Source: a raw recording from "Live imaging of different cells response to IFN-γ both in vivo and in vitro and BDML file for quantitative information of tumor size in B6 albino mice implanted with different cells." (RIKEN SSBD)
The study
Mouse tumour lines carry an interferon sensing probe, imaged in culture and in mice. Here IFN-gamma-responsive GAS elements drive mCherry-Akaluc luciferase in BrafV600E melanoma cells implanted subcutaneously in B6 albino mice. Knockouts are in the implanted cells, not the hosts.

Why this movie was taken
It is one of several whole-body sessions, with cohorts imaged repeatedly on successive days, so movies of one cohort are not independent replicates. This is day 9 after implantation. Anaesthetised mice lie in two rows of three: upper, parental cells; lower, IFN-gamma receptor knockout (Ifngr1-/-) cells. The file name suggests IFN-gamma 20 h earlier (inferred; dose, route and recipients unknown). Left panel: lit reference image, where strong luminescence can show. Right: luminescence of the same field, black-red-yellow-white, square-root scale, baseline-subtracted, lightly smoothed, fixed contrast not comparable between movies. 110 frames, 30 s apart, 0 to 54.7 min; nominally 500 µm per pixel (unverified). Frames 11-19 are black, filling a pause from 4.5 to 9.7 min, when AkaLumine-HCl was probably injected intraperitoneally (each mouse's time unknown). Light needs substrate, so change within the session mainly reflects substrate supply, not new transcription; brightness also depends on tumour size and depth.

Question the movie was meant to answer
Where and when is luminescence detected around substrate injection, and does it differ between the rows?

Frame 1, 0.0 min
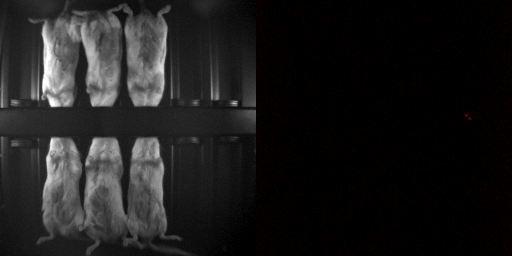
The system is a melanoma graft that reports on cytokine in its surroundings. When IFN-gamma, from host T and NK cells or given to the animal, binds IFNGR1/IFNGR2 on a tumour cell, JAK1 and JAK2 phosphorylate STAT1. STAT1 dimers then enter the nucleus and bind GAS elements, here driving mCherry-Akaluc. Akaluc accumulates over hours, but it emits only while oxidising AkaLumine with ATP and oxygen; the red-shifted light escapes tissue comparatively well. The session therefore probes enzyme already made, revealed as substrate reaches each tumour through the circulation.

Six anaesthetised mice lie with their heads toward the central divider, parental tumours in the upper row and Ifngr1-/- tumours in the lower. The knockout hosts can still make and sense IFN-gamma; only their implanted cells should be unable to respond, so light there would point to basal promoter activity or another STAT1 input, such as type I interferon.

Now the reporter is silent in both rows: no luminescence lies over any animal, and the two specks fall outside the bodies, probably detector events. Without substrate, this darkness cannot tell us whether Akaluc is present, but it shows that neither autoluminescence nor substrate left from earlier sessions gives detectable light at this contrast.

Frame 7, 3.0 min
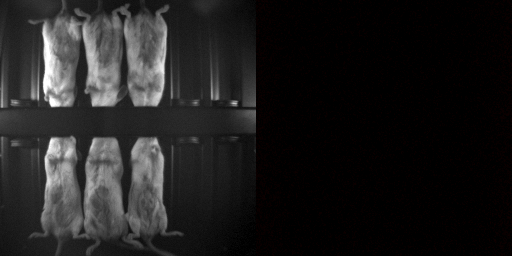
The grafts stay dark in both rows in every frame to 3.0 min, as expected if Akaluc, whatever its amount, has no AkaLumine to oxidise. The two specks beyond the animals are gone by 0.5 min and do not return, which supports reading them as detector events. The repeated darkness makes the pre-injection baseline firmer, but it still says nothing about STAT1 activity or how much enzyme the tumours hold, so the rows cannot yet be compared.

The animals are what change. One knockout-tumour host has a forelimb stretched out at 1.0 and 1.5 min and folded back by 2.0 min. The middle parental-tumour host has shifted by 2.0 min, exposing an ear, and another knockout-tumour host has turned at the chest by 3.0 min. These stepwise changes are probably handling to settle the mice, although movement under light anaesthesia is possible. They matter because posture alters how much tissue lies between a tumour and the camera, and so its later brightness.

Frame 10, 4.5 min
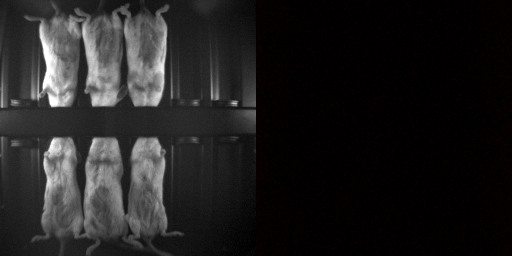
The tumours end the pre-injection baseline silent: neither parental nor Ifngr1-/- grafts emit in any frame up to 4.5 min, the last before the pause. With ten dark frames in hand, light that appears over an animal afterwards can be attributed to AkaLumine meeting Akaluc already made, though the darkness still cannot rank the rows.

The hosts, meanwhile, keep moving one at a time. One knockout-tumour host reaches a forelimb past its head at 3.5 and 4.0 min and has folded it back by 4.5 min. The knockout-tumour host that had turned at the chest rolls back by 3.5 min and stays there, while one parental-tumour host shifts its trunk and forelimb outward by 4.0 to 4.5 min. I earlier favoured handling, but such independent movements during uninterrupted 30 s imaging, which needs a closed dark chamber, now make spontaneous movement under light anaesthesia more likely. Anaesthetic depth may matter later, because it can alter circulation and thus substrate delivery.

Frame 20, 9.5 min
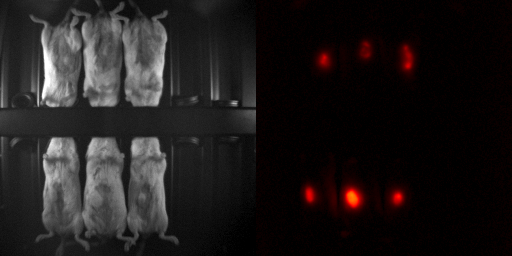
All six grafts now emit, so AkaLumine has reached Akaluc that the melanoma cells had already made. A dark baseline giving way to one compact source per animal across the pause supports substrate injection then, and the hosts' changed postures fit handling. New GAS-driven transcription is unlikely to explain so quick an onset in every animal.

The Ifngr1-/- grafts are not silent: the middle one is the brightest of all, and its two neighbours are at least comparable to the parental grafts. Akaluc in these cells cannot depend wholly on their own IFN-gamma receptor, unless the knockout is incomplete. Basal promoter activity or another STAT input is possible, while larger tumours or earlier substrate delivery could raise their brightness; one frame cannot separate these.

Two parental grafts emit unevenly, one patchy and one elongated with several foci, probably reflecting uneven perfusion, viable tissue or enzyme. The faint glow along a knockout-tumour host's flank, facing the brightest graft, is probably reflected light.

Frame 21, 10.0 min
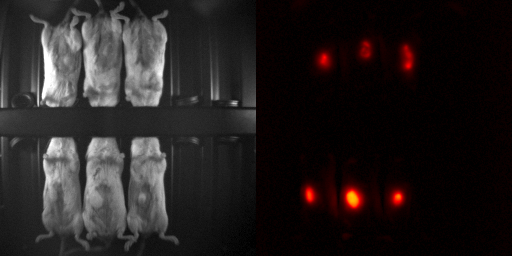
The melanoma grafts are all taking up AkaLumine fast, and Akaluc output climbs in both rows. Within 30 s the two outer Ifngr1-/- grafts and the middle parental graft roughly double their light, the left parental graft gains about two-thirds, and the right parental and middle knockout grafts gain about half. The middle knockout graft adds most light in absolute terms only because it was already brightest. Because the hosts hold their posture, a shift in overlying tissue is unlikely to explain the rise. It is also far too quick for new STAT1-driven transcription and translation, so substrate is probably still moving from the peritoneum through the blood into tumours that already hold enzyme.

Steep uptake in both genotypes gives no sign that receptor loss alters delivery. The parental patchy and multifocal patterns persist, so they reflect differences within the tumours rather than noise. The flank glow strengthens with the middle knockout graft, supporting scattered or reflected light rather than separate reporter cells.

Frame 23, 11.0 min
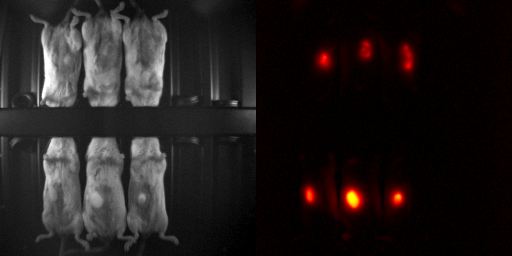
AkaLumine is still accumulating in most grafts, but the individual tumours now diverge. Over this minute Akaluc output rises by roughly a third to two-fifths in the middle and right-hand Ifngr1-/- grafts and in the left and middle parental grafts. The left-hand knockout graft levels off after its first surge, and the right parental graft gains only a few per cent. The hosts hold still, so the gains are probably more substrate per enzyme rather than less overlying tissue.

Both rows contain quick and slow tumours, which points to each graft's own blood supply or injection time rather than to the receptor. The parental grafts' lower light still cannot be read as less STAT1 activity.

In the lit image, the middle and right-hand knockout tumours stand out more as the surrounding fur dims, so their luminescence probably adds to the reflected light. That places the sources in the tumour masses themselves, not in the peritoneum where substrate was probably injected.

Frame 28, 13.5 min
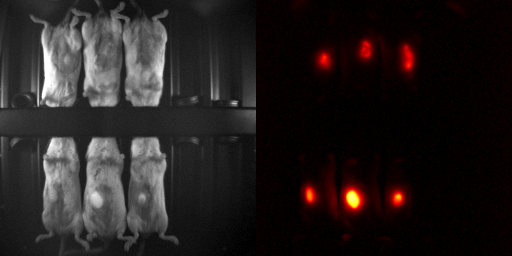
Five of the six grafts are still gaining Akaluc output as AkaLumine reaches them, and only the left parental graft pauses. The middle and right parental grafts rise most in proportion, by about 70% and 60%, the middle and left-hand Ifngr1-/- grafts by about 50% and 30%, and the right-hand knockout graft by about 10%. In the elongated right parental graft, the dimmer tissue between foci gains faster than the foci themselves, making the source more continuous by 13.0 to 13.5 min. Its host holds still, so substrate is probably reaching slowly perfused regions that already contain enzyme, which means part of this graft's unevenness was delivery lag. By contrast, the patchiness of the middle parental graft persists even as it brightens overall, consistent with lasting differences in viable cells, enzyme or vessels.

Continuing gain in both genotypes argues against a simple knockout effect on uptake. The right-hand knockout tumour stands out less in the lit image only because the fur is more brightly lit; its luminescence does not fall.

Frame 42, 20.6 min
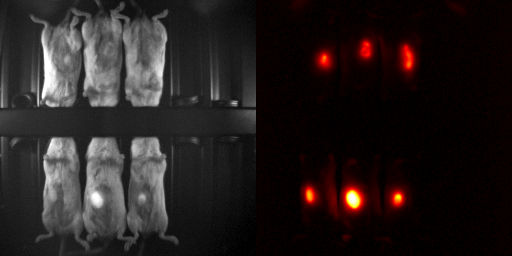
AkaLumine supply is still rising in the parental grafts while the Ifngr1-/- grafts reach their ceiling. Over seven minutes the right, left and middle parental grafts gain roughly 70, 60 and 45%, against about 40% in the middle knockout graft and a quarter in its two neighbours. The knockout grafts stop climbing at about 18 to 20 min, although the core of the brightest one now exceeds the display range, so a small further gain there could be hidden. With all hosts still, substrate is probably still arriving faster than it is lost in the parental tumours and about as fast as it is lost in the knockouts. That could reflect injection order or tumour vessels as readily as genotype.

The middle parental graft keeps the same bright rim and dim gaps, although its substrate has had longer to spread. Simple delivery lag therefore becomes less likely there; poorly viable or hypoxic tissue, little enzyme, or light absorbed by blood, scab or melanin could each explain the gaps.

The ranking is changing: the right parental graft has caught up with the two outer knockout grafts, so part of their early lead was a head start. The middle knockout graft stays far ahead, with tumour size and depth unresolved.

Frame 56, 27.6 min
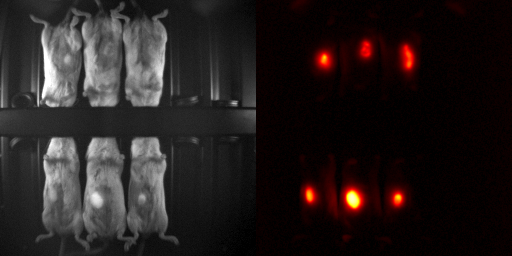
The grafts now fall into different phases of AkaLumine supply. The middle Ifngr1-/- graft passes its peak and loses about a fifth of its Akaluc output by 27.6 min, while its right-hand neighbour and the middle parental graft lose about a tenth. The left-hand knockout graft holds. The left parental graft instead gains about half, most of it after 23 min, and the right parental graft edges up. The hosts hold still, so extra overlying tissue is unlikely; more probably, clearance and oxidation of substrate now exceed delivery in the fading tumours, while delivery still leads in the rising ones. Falling tumour oxygen or perfusion could contribute to the fades.

Because a parental graft fades alongside two knockouts, decline cannot be assigned to receptor loss alone. Individual tumours peak at different times, perhaps through differences in vessels or injection time.

The middle parental graft's dim gaps persist. The left and right parental grafts have now drawn level with or passed the two outer knockout grafts, so any row comparison depends on when it is read.

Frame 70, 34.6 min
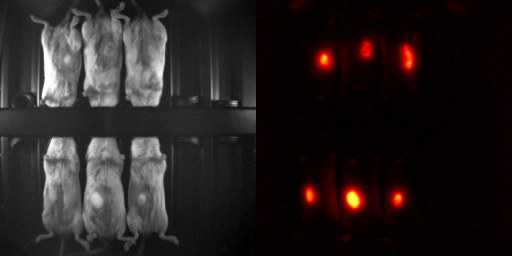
Substrate loss outpaces delivery in all three Ifngr1-/- grafts, while two parental grafts are still gaining. The middle knockout graft loses about another fifth of its output over the seven minutes, its neighbours about 13 to 17%, and the middle parental graft a little. The glow on the flank beside the brightest graft weakens with it, as scattered light should. The left and right parental grafts each gain about a fifth, the left one with swings that now exceed its neighbours' noise. The hosts hold still, so AkaLumine clearance and oxidation probably explain the fades, though falling tumour oxygen or blood flow could contribute; the late gains suggest slow delivery into two parental tumours.

The foci of the right parental graft and the dim gaps of the middle one persist, so these patterns outlast the uptake phase.

The middle knockout graft remains brightest even as it fades, but the left and right parental grafts now clearly outshine the other two knockouts. Enzyme content, tumour size and depth remain unseparated.

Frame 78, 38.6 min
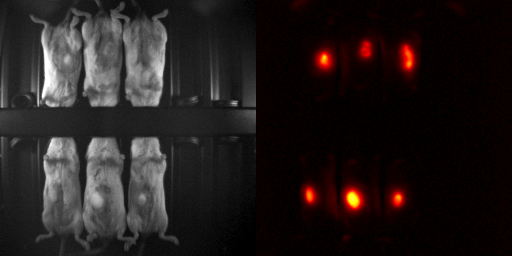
Substrate loss continues to outpace delivery in all three Ifngr1-/- grafts and in the middle parental graft. Over these four minutes the middle knockout graft loses nearly a fifth of its output, its neighbours about 5 to 8%, and the middle parental graft about 15%. The decline is gradual, without a step, and the hosts hold their posture, so a drifting AkaLumine balance remains more likely than a change in overlying tissue. Lower tumour oxygen or blood flow could still contribute.

The right parental graft holds near its highest output so far. The left parental graft climbs by about a third over some two minutes to 36 to 37 min and then falls back, a swing its neighbours do not share and its host's posture does not explain; uneven delivery of substrate or oxygen is a reasonable guess.

The steepest fade belongs to the tumour emitting most, which could mean that its high Akaluc activity uses up local substrate faster, but different clearance or injection time in that host would look the same. Because a parental graft fades too, the decline cannot be assigned to receptor loss alone.

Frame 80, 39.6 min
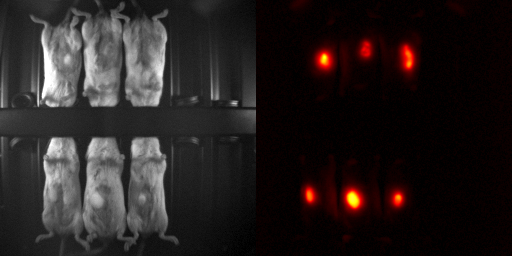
The left parental graft gains Akaluc output sharply while the other five stay near their slow courses. Over this minute its light rises by about a third, in two successive steps at 39.1 and 39.6 min. Its host holds still, and the neighbouring flank glows more with it, so the rise is emitted light rather than noise in the tumour's own image. One minute is too short for GAS-driven synthesis to add so much enzyme; a brief improvement in AkaLumine or oxygen supply is the likelier cause, although nothing here measures blood flow.

The middle Ifngr1-/- graft and the middle parental graft each lose about 3%, in line with their continuing fades, and the outer knockout grafts about 2%. Because Akaluc needs ATP and oxygen as well as substrate, this smoothness argues against an abrupt loss of blood flow or oxygen in those tumours. The foci of the right parental graft and the gaps in the middle one persist. The left parental graft is now the second brightest, so the outer knockouts no longer match the better-lit parental tumours.

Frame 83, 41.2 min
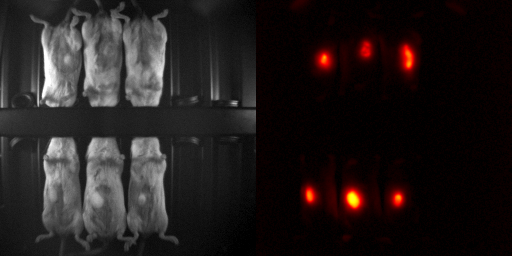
The left parental graft abruptly loses nearly half of its Akaluc output, while the other five keep their slow courses. Its light falls in two 30 s steps, by 40.1 and 40.6 min, and stays low through 41.2 min, undoing the gain seen by 39.6 min. Its host holds still and the other tumours do not dim in parallel, which argues against a shift in overlying tissue or a change in detection. Enzyme turnover and whole-body clearance of AkaLumine would be slower than this, so a brief drop in perfusion or oxygen, in the tumour or throughout that host, is the likelier cause, though unmeasured.

The middle Ifngr1-/- graft continues its gradual fade, losing about 8%, while the right parental graft stays near its highest level and the other three hold within a few per cent. The tumours' paler or darker look in the lit image needs care here, because the whole scene dims together. The middle knockout graft remains brightest.

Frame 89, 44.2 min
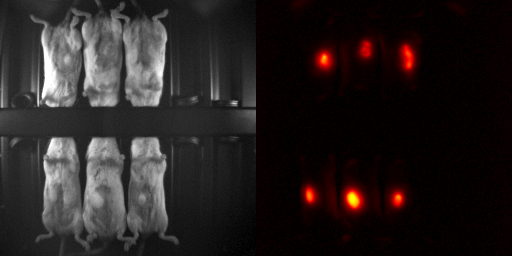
Two parental grafts now fluctuate strongly, and out of step with each other. The left one recovers from its dip to nearly its earlier maximum by 43.2 min, then loses about a third again by 44.2 min, so the earlier drop was not steady substrate loss. The right one, steady until 41.7 min, loses about a third of its output by 43.7 min, along its whole length and in both foci. Both hosts hold still, and neither change appears in the other mice. Changes of this size within one to two minutes are too fast for Akaluc synthesis or decay, so supply of AkaLumine or oxygen is the better guess, unproven without a perfusion measure.

The three Ifngr1-/- grafts and the middle parental graft decline smoothly by about 5 to 10%, as expected if clearance and oxidation exceed delivery. The middle knockout remains brightest. Receptor loss brings no row-wide loss of light, but the two outer knockouts now emit less than the left and right parental grafts on most frames. Tumour size, depth and enzyme content remain unseparated.

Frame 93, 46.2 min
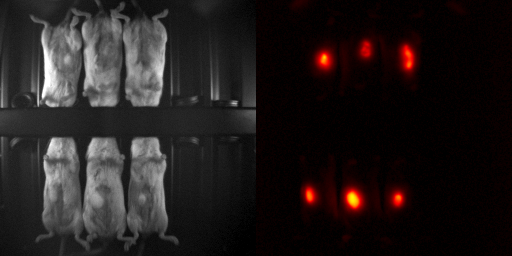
The right parental graft partly recovers from its dip, while the other tumours keep their courses. Its light is about a fifth higher than its low point by 45.2 min and remains above that low point at 46.2 min, so the fall seen by 43.7 min was a real but reversible drop, not the start of a steady decline. The left parental graft rises by about a fifth by 45.2 min and falls back. Both hosts lie still, so local or host-wide changes in delivery of AkaLumine or oxygen remain the better guess.

The middle Ifngr1-/- graft loses a further 9% and its right-hand neighbour 8%, smoothly and without a step, so clearance and oxidation still exceed delivery there; falling oxygen or perfusion is not excluded. The left-hand knockout graft holds, and the middle parental graft, with its gaps, drifts slightly lower.

More than half an hour after light was first seen, both genotypes still emit, so the tumours retain substrate as well as enough ATP and oxygen to use it.

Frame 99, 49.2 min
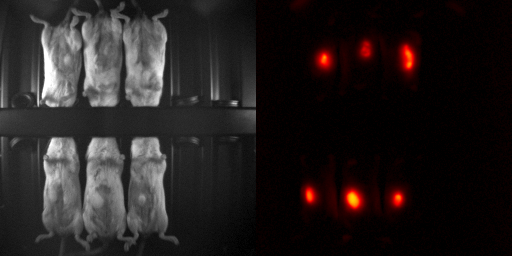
Substrate loss continues in the brightest tumour while the two fluctuating parental grafts again move apart. The middle Ifngr1-/- graft loses about 13% over these three minutes, without a step and with its host still, so the fade is well beyond flicker and probably reflects AkaLumine clearance and oxidation. The left-hand knockout graft and the middle parental graft slip by less, and the right-hand knockout graft pauses.

The left parental graft peaks at 47.2 min and then loses more than a third by 49.2 min. The right parental graft meanwhile climbs back to its earlier maximum by 48.7 min, completing its recovery. These opposite movements in two still animals argue against a shared change in illumination or detection and for separate changes in supply.

No tumour collapses for good. The middle knockout graft still leads, but by much less than before: receptor loss brings no row-wide deficit, and this late signal cannot separate basal promoter activity from another STAT input, incomplete knockout or tumour size.

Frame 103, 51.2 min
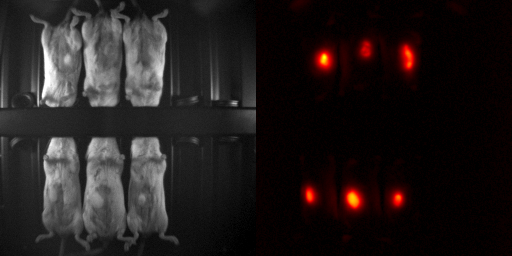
The left parental graft regains Akaluc output while the middle Ifngr1-/- graft and its neighbours slip by only about 5%. From its low at 49.2 min the left parental light rises in every frame and has nearly doubled by 51.2 min. Its host holds still and no other tumour rises with it, so neither overlying tissue nor detector gain readily explains the recovery. The tumour also stands out more from its surrounding skin in the lit image, by as much as its emission would add. The right parental graft meanwhile loses about a tenth after its recovery.

The left graft has now dipped and recovered repeatedly, with recent maxima about 4 min apart, too fast for GAS-driven synthesis. Tumour blood flow and oxygen are known to fluctuate, but typically at two to five cycles per hour [PMC7793090], slower than this. Fluctuating delivery of AkaLumine or oxygen is therefore only a guess here; a change in that host's circulation or breathing under anaesthesia is an alternative.

The middle knockout graft remains brightest.

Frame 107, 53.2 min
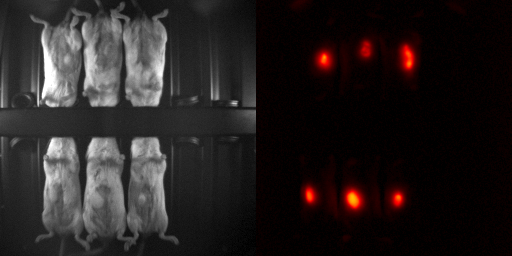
The left parental graft loses the Akaluc output it had just regained, while the other tumours keep their courses. It holds its maximum to 51.7 min, then falls by nearly half in 90 s, by 53.2 min. Its host lies still and the other tumours do not dim with it, so this looks like another fluctuation, probably in the supply of AkaLumine or oxygen, rather than steady substrate loss.

The same tumour also becomes less pale against its skin in the lit image. Weaker emission under stronger illumination accounts for this, while the light reflected by the tumour itself holds steady, so there is no sign that blood gathering in the tumour or skin absorbs the light. That does not exclude a change in blood flow, which could alter delivery without altering how the surface reflects.

The middle Ifngr1-/- graft still fades, by about 8% over these two minutes, and its neighbours by about 4%. It remains brightest, and receptor loss still brings no row-wide deficit in light.

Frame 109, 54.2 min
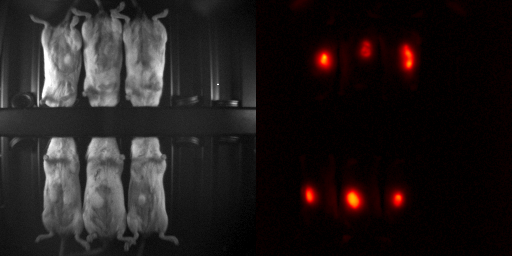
The left parental graft begins another partial recovery, while the other grafts scarcely change. Its light is still low at 53.7 min and about a third higher by 54.2 min than at 53.2 min. That step exceeds the flicker of the other tumours and resembles the start of its earlier rebounds, so a passing change in AkaLumine or oxygen supply again fits better than lasting substrate loss. The right parental graft gains slightly, and the middle Ifngr1-/- graft, still brightest, shows no resolvable fade over this minute.

In the lit image, the left parental tumour and the middle and right knockout tumours stand out more while the surrounding fur dims. Weaker illumination raises the visible share of emission in all of them, and in the left parental tumour the added emission contributes as well.

Late in the session, Akaluc activity therefore persists in both genotypes, with no row-wide deficit from receptor loss. Basal promoter activity, another STAT input, incomplete knockout and tumour size or depth remain unseparated.

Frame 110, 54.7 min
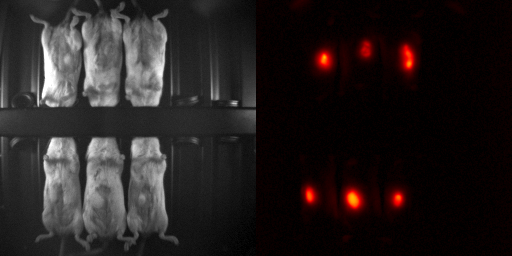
The grafts end the session with Akaluc still active: all six keep emitting, and none changes its output by more than about a tenth in this last 30 s. The hosts hold still. The middle Ifngr1-/- graft remains brightest, though it now gives less than a third of its peak light, the foci of the right parental graft persist, and so do the gaps in the middle one.

In the lit image, fur brightens in both rows and the tumours stand out less, because illumination varies while their emission hardly changes.

Across the session, light appears only after the pause and localises to the tumours. The three knockout grafts and the middle parental graft peaked at about 18 to 22 min and have since lost roughly 40 to 70% of their output, probably as AkaLumine was cleared and used. The left and right parental grafts rose for longer and then fluctuated, ending above the two outer knockouts. There is no row-wide deficit in the knockouts. In these animals, Akaluc output therefore does not simply report tumour-cell IFN-gamma sensing; enzyme source, tumour size and depth remain unseparated.

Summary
These melanoma grafts carry an IFN-gamma reporter. IFN-gamma binding its receptor activates STAT1, which drives Akaluc from GAS elements; the enzyme accumulates over hours and emits only with AkaLumine, ATP and oxygen. From 0 to 4.5 min both rows are dark while several hosts shift posture. When imaging resumes at about 9.5 min, all six tumours emit, and all rise steeply by 10.0 min, so substrate is reaching enzyme already made. The courses then diverge. The three Ifngr1-/- grafts and the middle parental graft peak at about 18 to 22 min and decline, the middle knockout graft losing about 70% of its peak light by 54.7 min and the others roughly 40 to 55%. The left and right parental grafts rise for some 30 min. The left one then swings up to twofold within minutes, and the right one drops by a third at 42 to 44 min and recovers by 48.7 min. Delivery and loss of AkaLumine are therefore not matched for most of the session, and their balance differs between tumours.

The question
The movie partly answers it. Where and when are clear: no animal emits before the pause (0.0 to 4.5 min), and all six emit from the subcutaneous tumours afterwards (9.5 to 54.7 min). Exact onset is hidden by the pause. The rows differ in time course more than in level: all knockout grafts peak early, two of three parental grafts late. The middle Ifngr1-/- graft is brightest throughout, but the outer two, brighter than any parental graft at first, are overtaken by the left and right parental grafts by about 28 min, so the comparison depends on when it is read. There is no row-wide deficit. Whether receptor loss changes reporter expression per cell or delivery cannot be judged from three animals per row, with tumour size, depth, injection time and IFN-gamma treatment unresolved.

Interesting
1. Ifngr1-/- grafts emit strongly. They also did in the day 3, 5 and 7 July sessions, while the positions inferred to hold Gnaq-/- Ifngr1-/- cells gave roughly a tenth or less of their light, so substrate alone does not produce it. Basal promoter activity, type I interferon acting through STAT1, or incomplete knockout could explain this. I am confident of the light, not its cause. Test IFNGR1 and phospho-STAT1 in recovered tumour cells, block IFNAR1, and normalise Akaluc to a constitutive second reporter and tumour volume.

2. The left and right parental grafts fluctuate, out of step, in still animals. I am confident of the swings: light scattered onto a neighbour follows the left graft, and the lit image shows the changes in both. The cause is a guess. Tumour blood flow and oxygen fluctuate at two to five cycles per hour in other work [PMC7793090], slower than the left graft's swings of about 4 min, so breathing or circulation under anaesthesia also deserves testing. Record respiration, oxygen saturation and tumour laser Doppler flow alongside the light.

3. Early peaks and late peaks. Akaluc may deplete local substrate in the brightest graft, but dimmer grafts fade too, so clearance, vessels or injection order are at least as likely. With D-luciferin, peak time shortens as subcutaneous tumours grow, presumably as vessels form [PMC2910476]. Inject mice in randomised order with recorded times, and reinject AkaLumine late: recovery would implicate substrate; failure would point to oxygen, ATP, perfusion or enzyme loss. The middle parental graft's lasting gaps need sections stained for mCherry, viability, hypoxia, vessels and melanin.

